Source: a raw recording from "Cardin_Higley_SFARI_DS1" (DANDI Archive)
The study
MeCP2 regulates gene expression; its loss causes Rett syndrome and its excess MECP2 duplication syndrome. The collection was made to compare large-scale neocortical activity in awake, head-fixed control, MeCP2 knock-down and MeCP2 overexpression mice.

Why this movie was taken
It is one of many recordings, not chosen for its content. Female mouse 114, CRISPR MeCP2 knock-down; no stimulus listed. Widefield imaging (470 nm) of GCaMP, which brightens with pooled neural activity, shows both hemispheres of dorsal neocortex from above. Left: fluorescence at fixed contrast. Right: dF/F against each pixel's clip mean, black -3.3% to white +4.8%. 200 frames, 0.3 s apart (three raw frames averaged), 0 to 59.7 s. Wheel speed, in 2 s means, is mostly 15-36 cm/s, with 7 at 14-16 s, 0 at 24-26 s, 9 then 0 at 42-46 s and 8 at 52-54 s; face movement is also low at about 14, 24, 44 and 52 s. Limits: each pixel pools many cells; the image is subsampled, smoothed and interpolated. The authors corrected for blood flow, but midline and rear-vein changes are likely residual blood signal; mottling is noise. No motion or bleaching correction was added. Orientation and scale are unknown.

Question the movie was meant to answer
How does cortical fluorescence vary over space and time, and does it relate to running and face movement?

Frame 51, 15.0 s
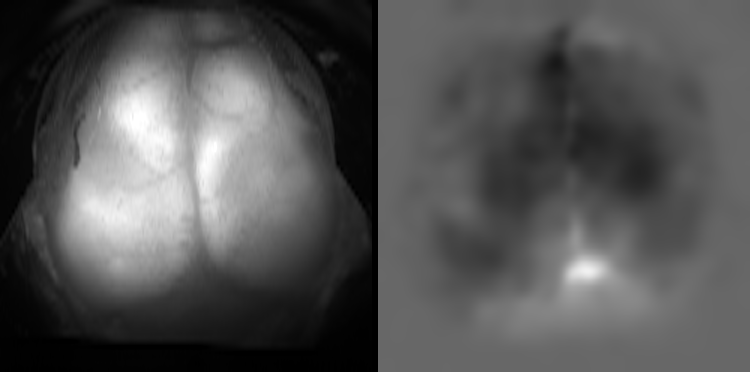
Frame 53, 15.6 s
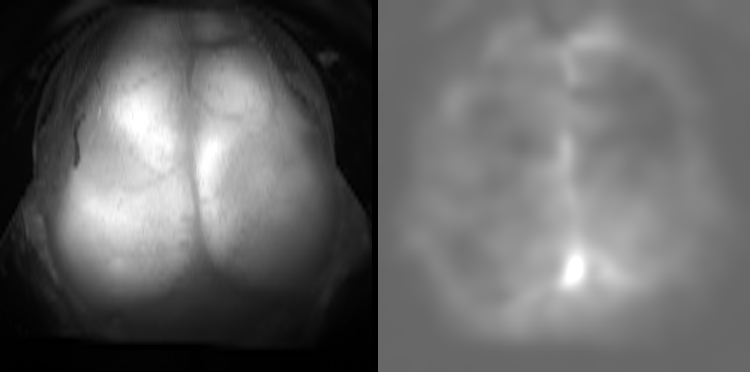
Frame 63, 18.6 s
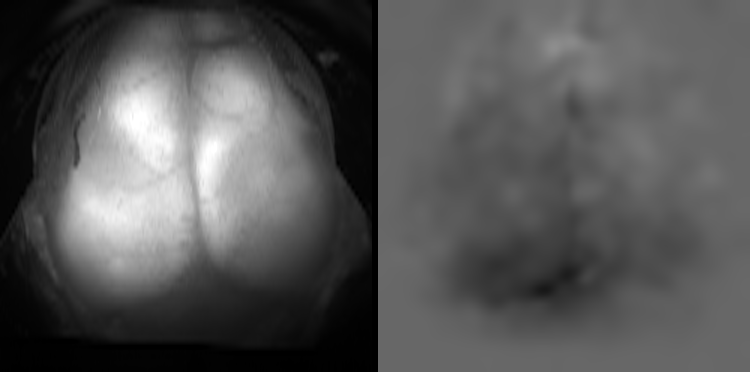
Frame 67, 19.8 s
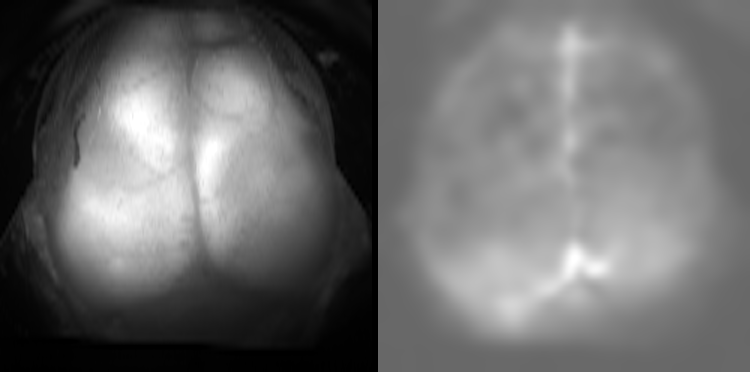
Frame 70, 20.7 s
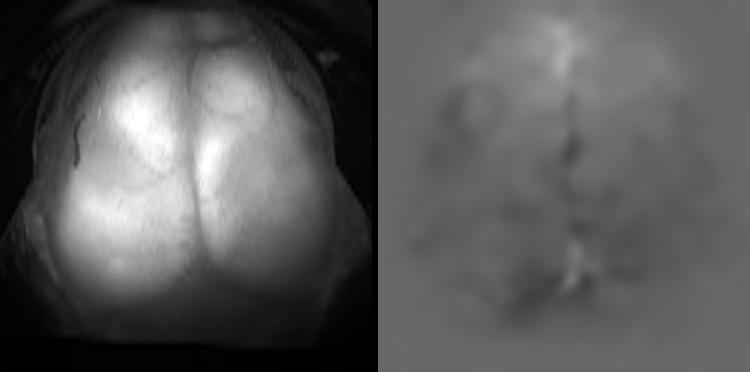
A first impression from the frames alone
Central cortex recovers after posterior and lateral cortex in repeated rebounds. Seen: at 15.0-15.3 s, 26.4 s, 40.5-40.8 s, 45.9 s and 54.0 s, paired central patches stay low while lateral or posterior cortex is at or above average; they catch up within about 0.3-1.5 s. The patches are symmetrical and set apart from the main veins, and the order recurs with the rear confluence bright (15.3 s), dark (40.8 s) or mixed (45.9 s), so that vessel does not set it. Known: running affects primary visual cortex briefly at onset and limb motor cortex more steadily (PMC5883328). Inference: posterior areas may receive an early arousal or visual drive, while central limb areas wait for actual stepping. The dark frontal sinus beside the patches is the main rival cause.

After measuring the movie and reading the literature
Paired central patches dim with slowing, without lag
Two mirror-image patches in the middle of this mouse's cortex dim more than their surroundings in pauses, but they brighten at the same moment as cortex further back in 12 of 13 rises, so the reported delay is mostly a difference in starting level.

Tests the claim needs but that could not be run: alignment to frame-rate wheel onsets, atlas registration, reflectance or GFP controls. What follows concerns timing between regions only.

The first reader saw paired central patches still dark while posterior or lateral cortex had recovered, and read a sequence: visual or arousal drive first, limb cortex at stepping.

The patches are real. They are mirror-image dark areas away from the main veins, darker than their ring in four of five named episodes, and their pixels do not clip.

The sequence is not there. Central and posterior half-rise times agree within 0.1 s in 12 of 13 rises; one is later. The median is -0.01 s (-0.07 to +0.02), unchanged when the regions are moved, while an injected delay of 0.3 s is returned as 0.28 s. Each region starts from a different floor: just before the jump, centre and posterior cortex had regained the same share of their own swing at 26.4 s (0.20, 0.16) and 40.8 s (0.38, 0.32), though at 15.3 s (0.10, 0.21) and 54.0 s (0.60, 0.88) the centre was behind. At 54 s the whole anterior half and frontal vessel were late too. Lateral cortex led by over 0.15 s in 2 of 13 rises. None of five other movies shows a median lag; of 39 rises there, 2 were late and 7 early.

Why the patches sit lower is less sure. They are below lateral cortex in five of five slow bins, but clearly below posterior cortex in only three. Their ring-subtracted signal follows wheel speed (0.77; 0.49 after allowing for the frontal sinus). Against patch specificity, frontolateral cortex follows speed as well (0.72), the sinus better (0.87), and removing both vessel signals abolishes the central correlation. Local speed coupling is above chance in three of five other movies and survives sinus correction in only two; it is absent in this mouse's other clip, which hardly stops. Estimated motion is under 0.2 display pixel but correlates with the patch signal (-0.56).

Processing: a clip-mean baseline from mostly running data makes pauses look dark, and averaging to 0.3 s hides small lags; neither would create local symmetrical patches, but incomplete blood correction could contribute.

A maintained running signal in limb cortex is the likeliest account, an inference resting on PMC5883328, with broad onset and somatosensory walking activity in PMC10120783, although that study saw no fall at stopping. GFP changes at running onset (PMC12119086) keep the vascular rival open. The record reports none of this. Little is left as new.

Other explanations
1. Real posterior-to-central sequence from early visual or arousal drive: about 4%. For: 1 of 13 rises (54 s). Against: 12 of 13, 0 of 5 other movies.
2. Residual blood or sinus signal sets the patch level: about 35% as main cause. For: sinus r 0.87, vessel regression abolishes the central correlation. Against: local bilateral minima off the midline, partial r 0.49. Sinus trace is clipped (14.5% of frames at seed pixel), so the correction is imperfect in both directions.
3. Lateness at 54 s is an anterior or vascular effect: about 60% for that event. The whole anterior half is late, sinus minus posterior +0.62 s, patch ring contrast only z -0.9.
4. Brain motion: about 5%. Left-panel shifts are tiny (sd 0.04 and 0.02 px, max 0.18 display px), but horizontal shift correlates -0.56 with ring-subtracted patch signal and vertical shift 0.52 with wheel speed, so motion is not fully excluded; such estimates can also follow brightness changes.
5. Display or clipping artefact: under 3%; patch seed pixels never clip.
6. MeCP2 effect: not testable with these numbers.

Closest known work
Nearest: PMC5883328 (opened). Widefield voltage imaging; limb sensorimotor cortex correlates positively with running (17 mice) with steady depolarisation in bouts, V1 transient, barrel cortex and LM hyperpolarised. Same: limb region follows running more than visual or barrel cortex. Differs: voltage, one hemisphere, no central lag claimed. Left as new: nothing firm; only two lateral-first rises.
PMC10120783 (passages opened). Widefield calcium; widespread rise at spontaneous locomotion start, S1 nodes largest in steady walk. Differs: at spontaneous stopping activation is maintained, unlike the fall here.
PMC12119086 (passages opened). GFP fluorescence changes at locomotion onset, varies over cortex, with the sagittal sinus suspected near ACC; supports the vascular rival. No patch pair in the passages read.
PMC11177117, PMC9671502: seen only as search results, not opened.

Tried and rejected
First automatic half-rise windows spanned several events and gave invalid delays of 1.5 s or more; their central-lateral Wilcoxon p 0.04 is not used. Replaced by short windows with delay injection and region jitter. Seed maps after global regression create negative lobes, used for location only. Principal components: paired central modes in some movies, small and mixed with vessels. Falls into pauses: central minus posterior +0.06 s, minus lateral -0.05 s, no consistent order. Central-minus-posterior speed coupling mostly disappears given the sinus (0.19; others -0.29 to 0.46), so it is not claimed. Knock-down versus control dropped: too few animals.

